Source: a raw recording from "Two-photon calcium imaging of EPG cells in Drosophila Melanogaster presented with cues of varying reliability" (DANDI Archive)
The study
The authors image EPG neurons, the head-direction (compass) cells of the Drosophila central complex, while flies receive direction cues of varying reliability. They ask how cue reliability shapes the head-direction signal and how cues are combined and learned.

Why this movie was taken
It is one of many recordings, not chosen for what it shows. A head-fixed adult female (fly 51, 60D05/GCaMP7f) walks on an air-supported ball; in closed loop, the cue moves with her turns. A bright stripe alone is on until 19.8 s (end of a 589 s block), then wind alone, before any cue conflict. GCaMP7f brightens with calcium, a proxy for activity. The protocerebral bridge runs across the frame; each half maps all directions. Top: fluorescence. Bottom: rise above each pixel's 20th percentile, where leftover brain movement also shows. Two-photon, mean of 12 planes (no depth information), 3 volumes averaged per frame, about 0.33 s apart, 0 to 59.48 s; rigid in-plane motion correction, smoothed, fixed contrast, rotated, possibly mirrored; scale not recorded. Cumulative ball heading: 0° at 0 s, 84° at 16.5 s, -3° at 21 s, -161° at 27 s, 12° at 31.5 s, -133° at 34.5 s, -232° at 42 s, -161° at 46.5 s, -470° at 58.5 s.

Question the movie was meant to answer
How does activity across the bridge relate to the fly's turning, and does this differ before and after the cue switch?

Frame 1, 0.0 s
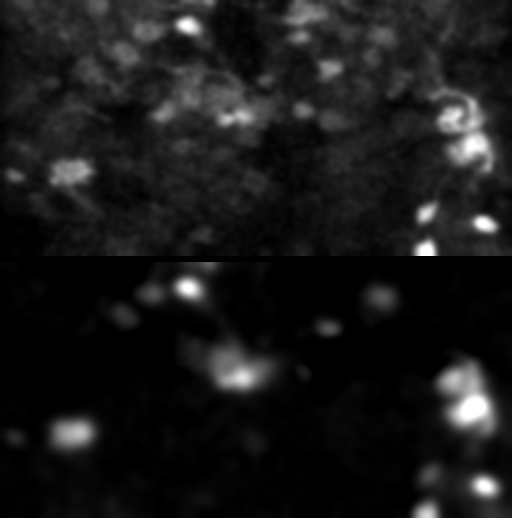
The EPG neurons are the fly's compass. Each takes input in one wedge of the ellipsoid body, a ring, and sends an axon to one glomerulus of the protocerebral bridge. Other work shows that local excitation and broad inhibition hold a single bump of activity on the ring. The bump appears once in each half of the bridge, and because each half is a full circle, its inner and outer ends represent neighbouring directions. Turning signals from partner neurons shift the bump, while ring neurons carrying visual or wind information anchor it through plastic synapses. Removing the stripe and then offering wind alone will test whether the bump keeps following her turns when the anchoring sense changes.

Now, with the stripe on, the network already holds a confined bump. GCaMP7f calcium is high in two adjoining glomeruli at one outer end of the bridge, in a patch near the midline and in one glomerulus at the opposite outer end, while the stretches between are quiet. These sites fit one direction lying where the map wraps around, rather than three competing headings. The compact spots above and below the bridge are probably cell bodies; the bright ones may belong to the active EPGs. A single frame cannot show whether the bump is moving, and its position gives no absolute heading.

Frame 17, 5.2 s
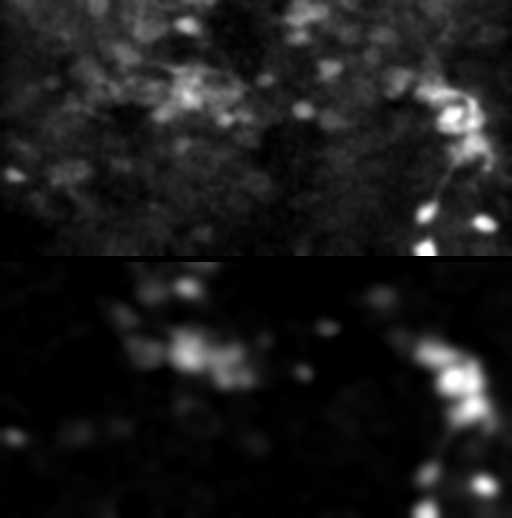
The EPG bump has rotated by roughly one glomerulus, and its matching movement in both halves of the bridge supports the single wrapped bump proposed earlier. Calcium falls in the isolated outer glomerulus within the first 1.6 s, as cells just outward of the midline patch become active. From about 3.6 s, the opposite half recruits a third glomerulus on the inner side of its bright pair, while its outermost glomerulus dims. By 5.2 s activity is also spreading further outward in the first half. Both copies therefore move the same way across the bridge, as expected if one direction signal turns around the ring; a general rise in excitability would not silence the trailing cells.

PEN neurons probably drive this by exciting neighbouring EPGs during a turn, while inhibition suppresses those left behind. The fly's heading is 29° at 4.5 s and 44° at 6 s, so a positive turn of about the same size accompanies the shift. The stripe, moving with her turns, could also pull the bump, so self-motion and vision cannot be separated. A thin neurite now links one compact spot to the outer glomeruli, supporting its identification as a cell body.

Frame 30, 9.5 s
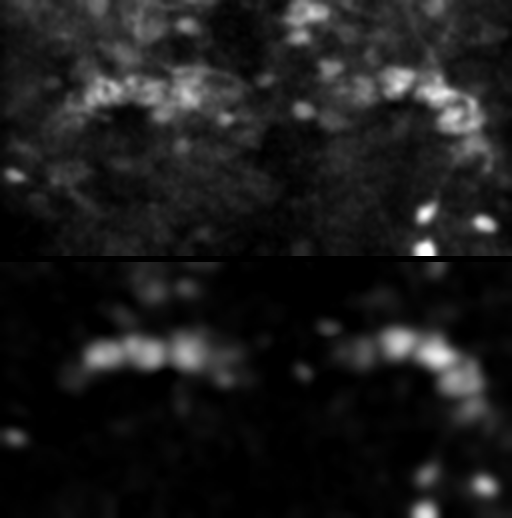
The EPG network first holds its bump, then swings it quickly in the direction it took earlier. Until 8.2 s the active cells stay near the outer end of one half and the midline side of the other, apart from small back-and-forth shifts shared by both halves. Between 8.2 and 9.5 s calcium spreads inward in the first half and outward in the second, while the cells left behind dim. The bump's centre moves a little over one glomerulus, about 55° if each represents 45°.

A fast, matched shift after a pause fits a turn by the fly, with PEN input probably pushing the bump while the moving stripe supports it. Her heading rises from 29° at 7.5 s to 46° at 9 s and 58° at 10.5 s, so the sign matches the first shift, but the bump travels further than she turns. The bump now spans about three to four glomeruli per half, probably partly because GCaMP7f decays slowly and each frame averages three volumes. The neurite from the compact spot fades along with the outermost glomerulus, strengthening its identification as an EPG process.

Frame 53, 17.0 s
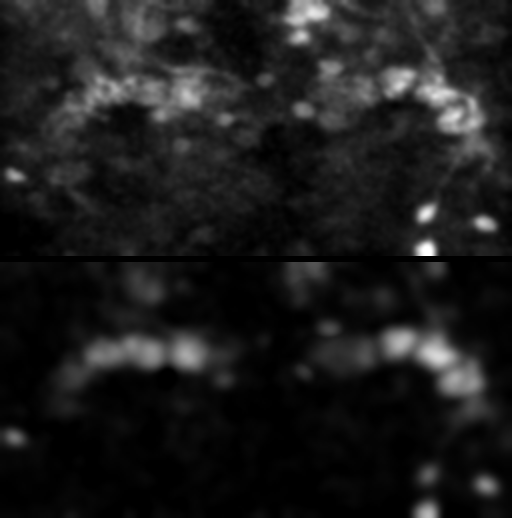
The EPG compass wavers around one direction, with a quick excursion and return but little net travel. The bump slips back slightly by 10.8 s, recovers over 12.1-13.1 s, then swings back by about one glomerulus at 15.7 s. Calcium then rises strongly in the outer glomeruli of the half where the bump began, while the other half's activity moves toward the midline. By 17.0 s both copies have returned near their 9.5 s positions. Since both halves reverse together, the single direction signal moved, as brief turns back and forth would produce through PEN input and stripe motion. Her heading does the same: it falls from 61° at 13.5 s to 34° at 15 s and rises to 84° at 16.5 s.

The longer comparison is informative: the fly has turned 84° by 16.5 s, and the bump now sits about two and a half glomeruli from its starting place, roughly 110° if each represents 45°. The compass therefore follows the sign of her net turning, with some extra travel. This fits both stripe anchoring and self-motion integration, since the stripe turns with her.

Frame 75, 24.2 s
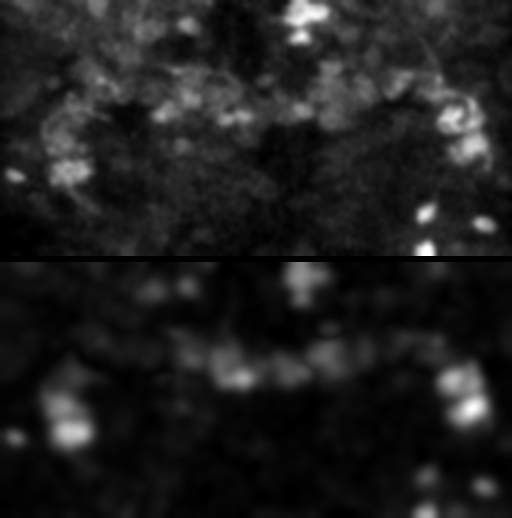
The EPG network keeps its bump through the loss of the stripe at 19.8 s, then swings it abruptly under wind alone. Until 22.6 s the same central glomeruli stay active, apart from a slip of under one glomerulus that began before the switch and then reversed. Recurrent excitation, wind input or both could sustain this. The fly's heading meanwhile falls from 84° at 16.5 s to 9° at 22.5 s with no matching net shift, a mismatch that begins while the stripe is still on.

At 22.9 s calcium is briefly weaker and spread across most of both halves, then the bump re-forms near its old place. By 23.9 s it peaks in the outer cells of one half, and by 24.2 s both copies straddle the wrap. The bump has swept back about three and a half glomeruli, roughly 150°, through its starting place and a little beyond. The intermediate peak favours a fast rotation over a handover between two bumps.

Her heading drops from 9° at 22.5 s to -94° at 24 s. The sweep reverses the shift that accompanied +84°, so it has the sign expected for this turn, probably relayed by PEN neurons. It exceeds the turn and reduces the earlier mismatch, so wind may also be correcting the compass.

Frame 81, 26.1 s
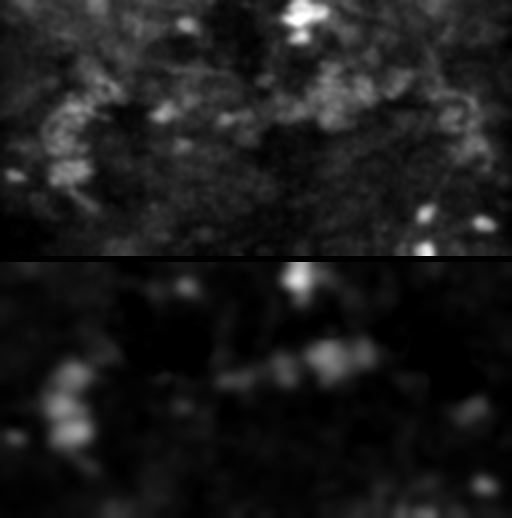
Under wind alone, the EPG network keeps rotating its bump, now through the wrap and more than one glomerulus past where it began. In one half, calcium drops sharply by 24.5 s in the inner member of the outermost pair, then fades more slowly in the outermost glomerulus while cells near the midline strengthen and activity spreads outward. In the other half the midline patch weakens and the active outer group recruits its inner neighbour. Both copies thus advance by about one glomerulus, continuing the previous sweep and opposite to the stripe-period shift.

This handover between neighbours favours a moving bump over a second jump. The direction fits her net negative turn, from 9° at 22.5 s through -94° at 24 s and -96° at 25.5 s to -161° at 27 s, so PEN drive is probably rotating the bump; wind input moving with her could help. The compass therefore keeps the same sign under wind as it had with the stripe, when a positive turn moved the bump the other way. Peak calcium also falls, perhaps because wind supports the bump less strongly or her walking changed; these frames cannot separate the two.

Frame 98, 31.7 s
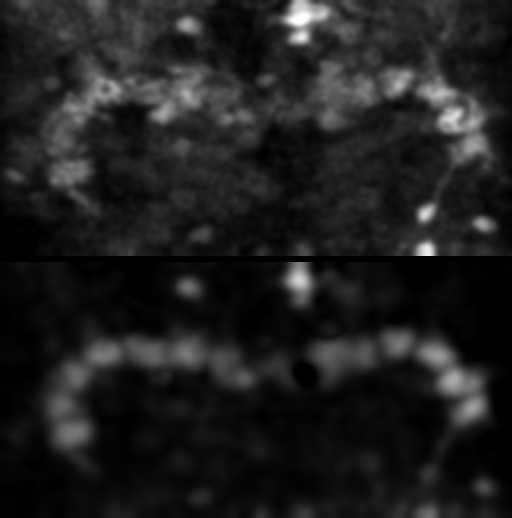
The EPG network keeps its bump near the wrap for several seconds, then swings it back and becomes active around almost the whole compass. Until 30.4 s the outer group in one half and the midline group in the other only waver, moving forward at 27.1 s and back by 28.1 s, as her heading dips to -161° at 27 s and returns to -123° at 28.5 s. From 30.7 to 31.4 s the bump moves more than one glomerulus back: calcium returns to the nearly silent outer glomeruli of one half and to the midline-side cells of the other, while the former leading cells dim. By 31.7 s calcium lies along both halves with almost no peak, and the neurite to the outer glomeruli brightens too.

The fly turns from -120° at 30 s to 12° at 31.5 s. The bump leaves in the direction that accompanied positive turning with the stripe, so PEN drive probably swept it around so quickly that GCaMP7f decay left a trail. A brief loss of inhibition or arousal could still add to the spread, because the 31.7 s frame itself has no clear peak.

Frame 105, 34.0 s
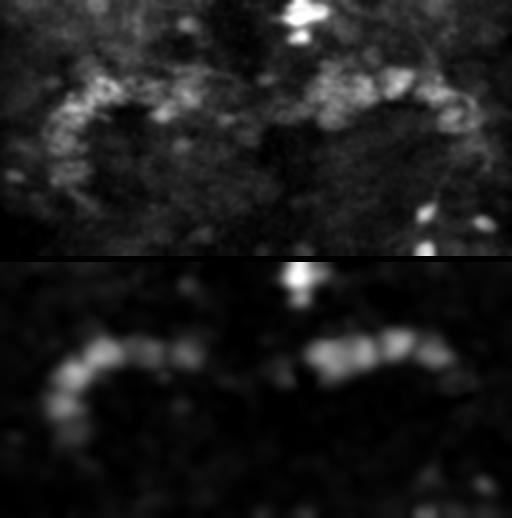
The EPG network recovers a direction-selective bump over about two seconds, though a broad one. At 32.0 s calcium rises in the cells beside the midline in one half, while most other glomeruli stay lit. The outer glomeruli of that half then fade, partly recover at 33.3 s, and are almost silent by 34.0 s, their neurite fading too. In the other half the cells nearest the midline and the outermost glomerulus dim, leaving the outer-to-middle cells strongest. These positions match as two copies of one broad bump, so inhibition has probably regained control.

The bump ends one to two glomeruli beyond its position before the widespread activity, further outward in the half with the midline group and further inward in the other. The fly's heading also returns, from -120° at 30 s through 12° at 31.5 s and -64° at 33 s to -133° at 34.5 s. A fast excursion and return, blurred by GCaMP7f decay, therefore fits, and the outward leg did show a leading edge. On the return no clean travelling peak is visible: the favoured cells are already those near the old site at 32.0 s. A transient loss of inhibition, with the old bump surviving underneath, thus remains possible.

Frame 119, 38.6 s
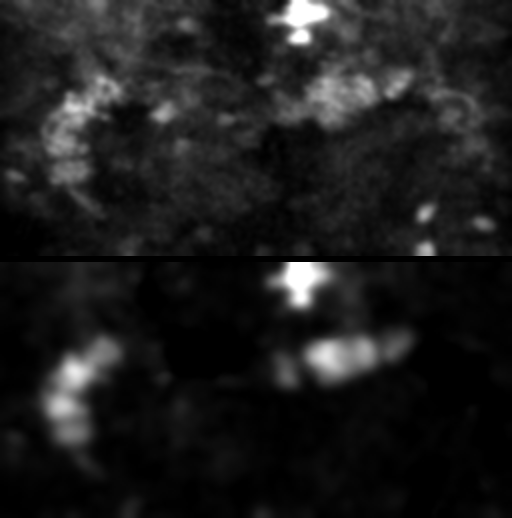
Under wind alone, the EPG network holds a broad bump for about four seconds, then abruptly sharpens and shifts it. Calcium weakens across both halves at 34.6-35.6 s, as activity spreads briefly to the outer glomeruli of one half, then recovers by 37.9 s near the 34.0 s position. By 38.6 s that half's outward flank is silent and its cells nearest the midline are strongest. In the other half the midline-side cells switch off while the outermost glomerulus and its neurite brighten. Both copies thus move by up to one glomerulus, opposite to the 24.5-26.1 s shift.

The flanks go dark within about 0.7 s, so GCaMP7f decay cannot explain four seconds of breadth. Her sampled heading stays within about 10° from 34.5 s (-133°) to 39 s (-137°), so sustained weak inhibition is the simpler explanation, though brief swings between samples remain possible. Other work finds that bump width hardly changes with turning speed (PMC5440168), which also points away from turning as the cause. The narrowing and shift come without a net turn of that sign, so stronger inhibition, perhaps with a pull from wind, is more likely here than a PEN-driven rotation.

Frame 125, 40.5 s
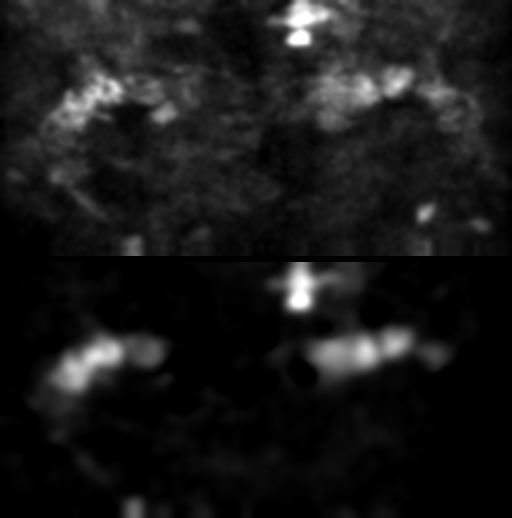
The EPG network holds its bump for about a second, then rotates it by about one glomerulus, undoing the previous shift. Until 39.5 s both copies stay in place with only small flicker. From 39.9 to 40.5 s, calcium falls in the outermost cells of one half as their inner neighbours brighten and a further inner glomerulus switches on. In the other half the midline-side cells dim, the peak moves outward and a new outer glomerulus lights. The glomeruli themselves stay in place, so brain movement cannot explain this handover.

The bump stays about three glomeruli wide as it travels, so the ring is probably passing one activity packet along, with PEN input exciting the leading side and inhibition silencing the trailing one. This direction is opposite to the stripe-period shift that accompanied +84°, and she is turning the opposite way: her heading goes from -137° at 39 s to -186° at 40.5 s. The bump moves about 40-45° over the same time, so sign and size both agree. Wind moving with her could help, but no counter-turn is needed.

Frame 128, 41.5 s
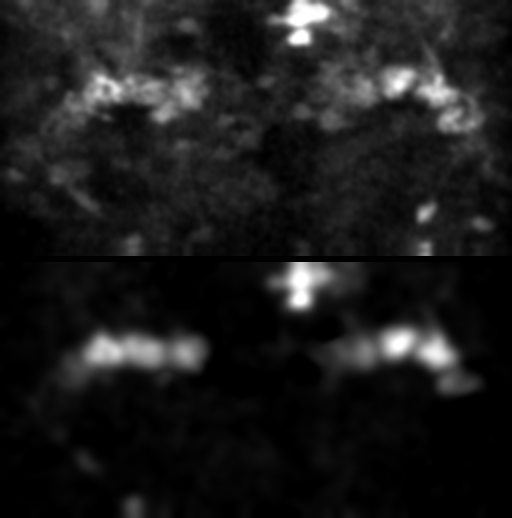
The EPG network keeps rotating its bump the same way, by about one more glomerulus, fastest between 40.9 and 41.2 s. In one half the outermost active cells dim while an inner glomerulus that was nearly silent switches on. In the other half the midline-side cells fade, the peak moves outward and calcium appears in the glomerulus next to the far end. By 41.5 s both copies have nearly settled, with a faint trailing edge that probably reflects GCaMP7f decay.

The peak stays strong and the bump three to four glomeruli wide, so the ring carries an intact packet without the spread and weakening of 22.9 s or 31.7 s. A fast step suits a brisk turn relayed by PEN neurons, though wind input could produce it too. Her heading falls from -186° at 40.5 s to -232° at 42 s, close to the bump's roughly 50°. This is another wind-period advance in the negative-turn direction, after 24.2-26.1 s, and the stripe-period shift during positive turning ran the other way. The sign linking turn to shift is therefore consistent so far.

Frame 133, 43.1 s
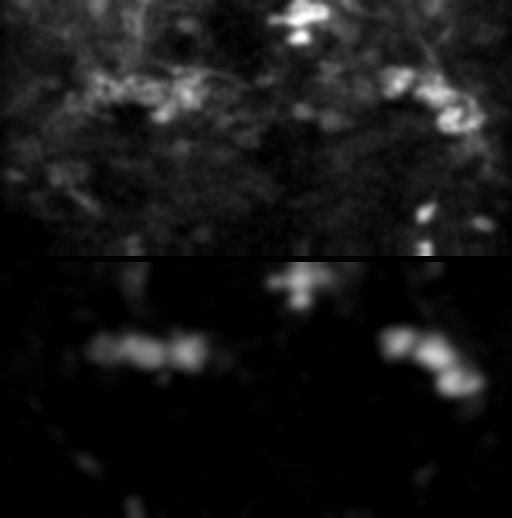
Under wind alone, the EPG network lets its bump creep on in the same direction, by roughly half to one glomerulus over 1.6 s, while its activity weakens. In one half of the bridge, the outer member of the active trio dims steadily and the innermost nearly matches its neighbour by 42.8 s. In the other, the faint midline-side edge is nearly gone by 42.5 s, the peak passes to the next glomerulus outward, and the next-to-outermost glomerulus strengthens unevenly.

The early loss of that faint edge is consistent with the GCaMP7f decay proposed earlier, but the later recruitment of leading cells shows that the bump itself moved. The direction is that of negative turning, yet heading rises slightly from -232° at 42 s to -216° at 43.5 s. The creep therefore probably reflects the tail of her preceding negative turn, a lag, drift of a weakly anchored ring, or wind, and not the small positive turn. Peak calcium falls in both copies without renewed spreading, so excitation has probably weakened while inhibition still confines the bump.

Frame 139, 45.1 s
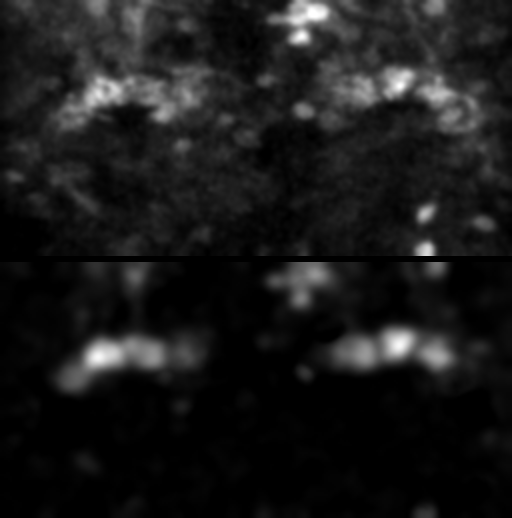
Under wind alone, the EPG network briefly holds its fading bump, then reverses it and strengthens it. Until 43.8 s the same three glomeruli stay active in each half, with calcium sagging slightly. By 44.4 s the cells on the former trailing side brighten first. In one half a silent inner glomerulus then switches on as the outer glomerulus on the other flank goes dark. In the other, the inner cells dim and activity spreads outward. Both copies move back about one glomerulus, mostly between 44.4 and 45.1 s, undoing much of the preceding advance.

Renewed excitation on one flank, with inhibition silencing the other, suits PEN input during a turn, though a wind-driven pull remains possible. The stronger peak also fits a turn, since in other work the EPG bump grows with turning speed (PMC5440168).

Her heading rises from -216° at 43.5 s to -193° at 45 s, part of a +71° turn between 42 and 46.5 s. The bump moves in the same direction as it did during positive turning with the stripe, and opposite to the 24.2-26.1 s and 39.9-41.5 s advances, which came with negative turning. Sign and timing now agree across both cues.

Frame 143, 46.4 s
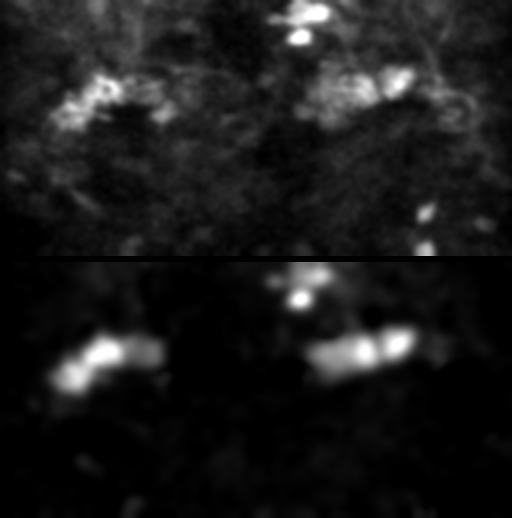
Under wind alone, the EPG network pauses, then carries its bump further along the reversed path that began at 44.4 s, by nearly one more glomerulus. The bump slips slightly forward at 45.4 s. From 45.8 s calcium falls on the former leading flank: in one half the inner cells dim while the outer glomerulus brightens, and in the other the outer glomerulus goes nearly dark as midline-side cells switch on. Peak calcium rises, and two cell bodies near the midline brighten as others fade, as expected if different EPGs now carry the signal.

PEN input during a turn probably drives this second step, and inhibition keeps the packet narrow. Her heading rises from -193° at 45 s to -161° at 46.5 s, about the 32° that the bump moves. The link is less exact over longer times: her heading was also -161° at 27 s, but the bump then lay one to two glomeruli away. Heading and bump therefore share a sign and roughly a scale under wind, while their offset has drifted. Moving wind could produce this tracking as readily as self-motion.

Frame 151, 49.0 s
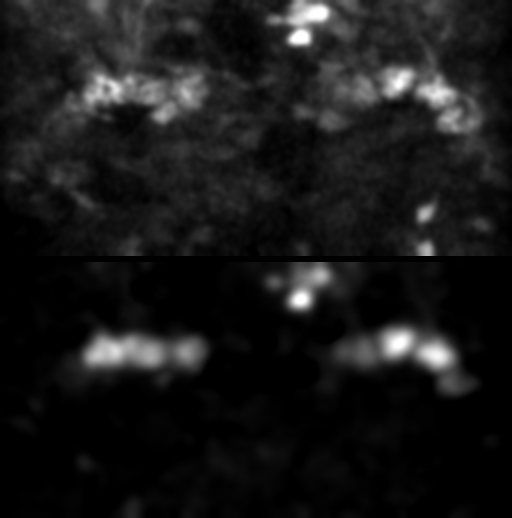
Under wind alone, the EPG network reverses its bump again and carries it back by about one glomerulus over 2.6 s, undoing much of the movement since 44.4 s. The leading cells switch on gradually from 46.7 s, step up by 47.7 s, pause, then advance again by 49.0 s. In one half the outermost active cells fade as a quiet inner glomerulus lights up; in the other, calcium drains from the midline-side cells, the next glomerulus outward brightens, and a further outer one joins last. The trailing cells fade slowly, probably partly from GCaMP7f decay, but recruitment ahead shows true movement.

This stop-start handover suits small turns relayed by PEN cells, though wind could pull the bump too. Her heading falls from -161° at 46.5 s to -183° at 48 s and -257° at 49.5 s, so this direction again pairs with negative turning, as during the 24.2-26.1 s and 39.9-41.5 s advances. The bump moves about 50° by 49.0 s, somewhat less than she has turned, so it may lag a fast turn slightly.

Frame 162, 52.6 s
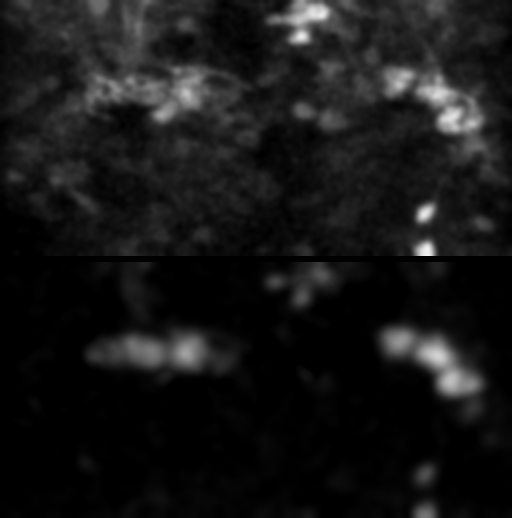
Under wind alone, the EPG network carries its bump on in the same direction as the last shift, by about half to one glomerulus, with one small step back. By 50.3 s calcium has left the midline-side edge of one half as its outer glomerulus brightens; in the other half, the outer cells dim and the inner ones become strongest. The bump slips back slightly at 51.3-52.0 s, then advances by 52.6 s, faintly recruiting a new leading glomerulus in each half. Cell bodies near the midline dim while two below the bridge brighten, consistent with a different set of EPGs taking over.

The bump stays two to three glomeruli wide, so inhibition probably still confines it even as peak calcium falls. Small turns relayed by PEN cells could give this halting advance, as could wind or drift. Her heading shows a similar course: -257° at 49.5 s, a slight return to -250° at 51 s, then -298° at 52.5 s. She has turned about -137° since 46.5 s while the bump has moved about 85°, so it trails her by about one glomerulus.

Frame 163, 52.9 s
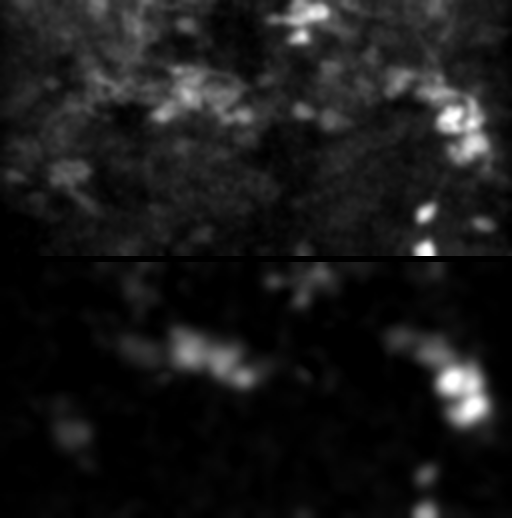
The EPG network abruptly speeds up the halting advance of the last few seconds, carrying its bump more than one glomerulus further the same way in a single 0.33 s step. In one half calcium collapses in the two inner members of the active group, while the outer glomeruli, including one only faintly active before, become the brightest. In the other, the outer cells dim as those nearer the midline switch on. That half's far outer glomerulus also lights faintly, as expected of a leading edge crossing the wrap.

The bump moves about 60°, or roughly 190° per second, as in a brisk turn relayed by PEN cells, though a wind-driven pull is not excluded. Her heading falls from -298° at 52.5 s to -396° at 54 s, so a fast negative turn spans this step. Because the bump had been trailing her, part of the step may be catching up. Stronger excitation during such a turn could explain the higher peak, but the brightening is greatest in one half, so differences in GCaMP7f expression or input between glomeruli may contribute.

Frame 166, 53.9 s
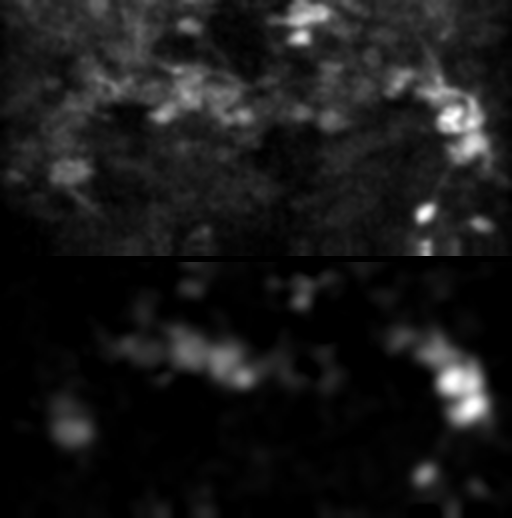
The EPG network keeps the position it reached in the last fast step, wavers back slightly, then begins to extend across the wrap. At 53.3-53.6 s calcium partly returns to the trailing flank: the two inner members of the active group in one half brighten, as do the outer cells of the other half's central group. By 53.9 s both flanks have weakened again, while the latter half's far outer glomerulus is clearly brighter. Its counterpart, the midline-side edge of the first half, shows only a faint rise.

The strongest outer glomeruli stay lit throughout, so the step was a lasting displacement. GCaMP7f decay would not re-brighten trailing cells, so a small counter-turn relayed by PEN neurons, or briefly weaker inhibition, probably did. Her heading falls from -298° at 52.5 s to -396° at 54 s, so any counter-turn was brief. The new leading activity suggests that excitation again favours the direction of that negative turn. A cell body below the outer glomeruli also brightens, consistent with those EPGs staying active.

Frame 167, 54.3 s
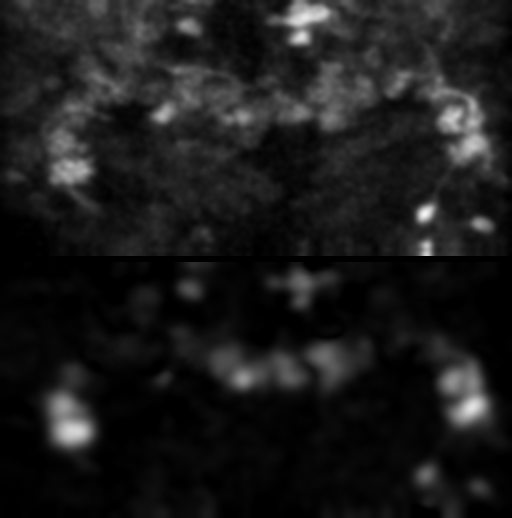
The EPG network resumes its fast rotation, carrying the bump across the wrap in both halves of the bridge within one 0.33 s step. In one half, the inner members of the central group almost go dark, activity persists beside the midline, and the far outer glomerulus brightens strongly with its inner neighbour. In the other half, the inner flank of the outer group fades, the outer glomeruli dim but stay lit, and midline-side glomeruli switch on. This clear recruitment confirms that the faint midline rise at 53.9 s was probably a real leading edge.

The shift is nearly one and a half glomeruli, so the speed resembles that of the 52.9 s step. Each copy is now split between the two ends of its half, as one packet straddling the wrap would be. PEN input during a turn probably drives this, with inhibition silencing the trailing cells, though wind could contribute. The direction again suits her negative turning, from -298° at 52.5 s through -396° at 54 s to -448° at 55.5 s.

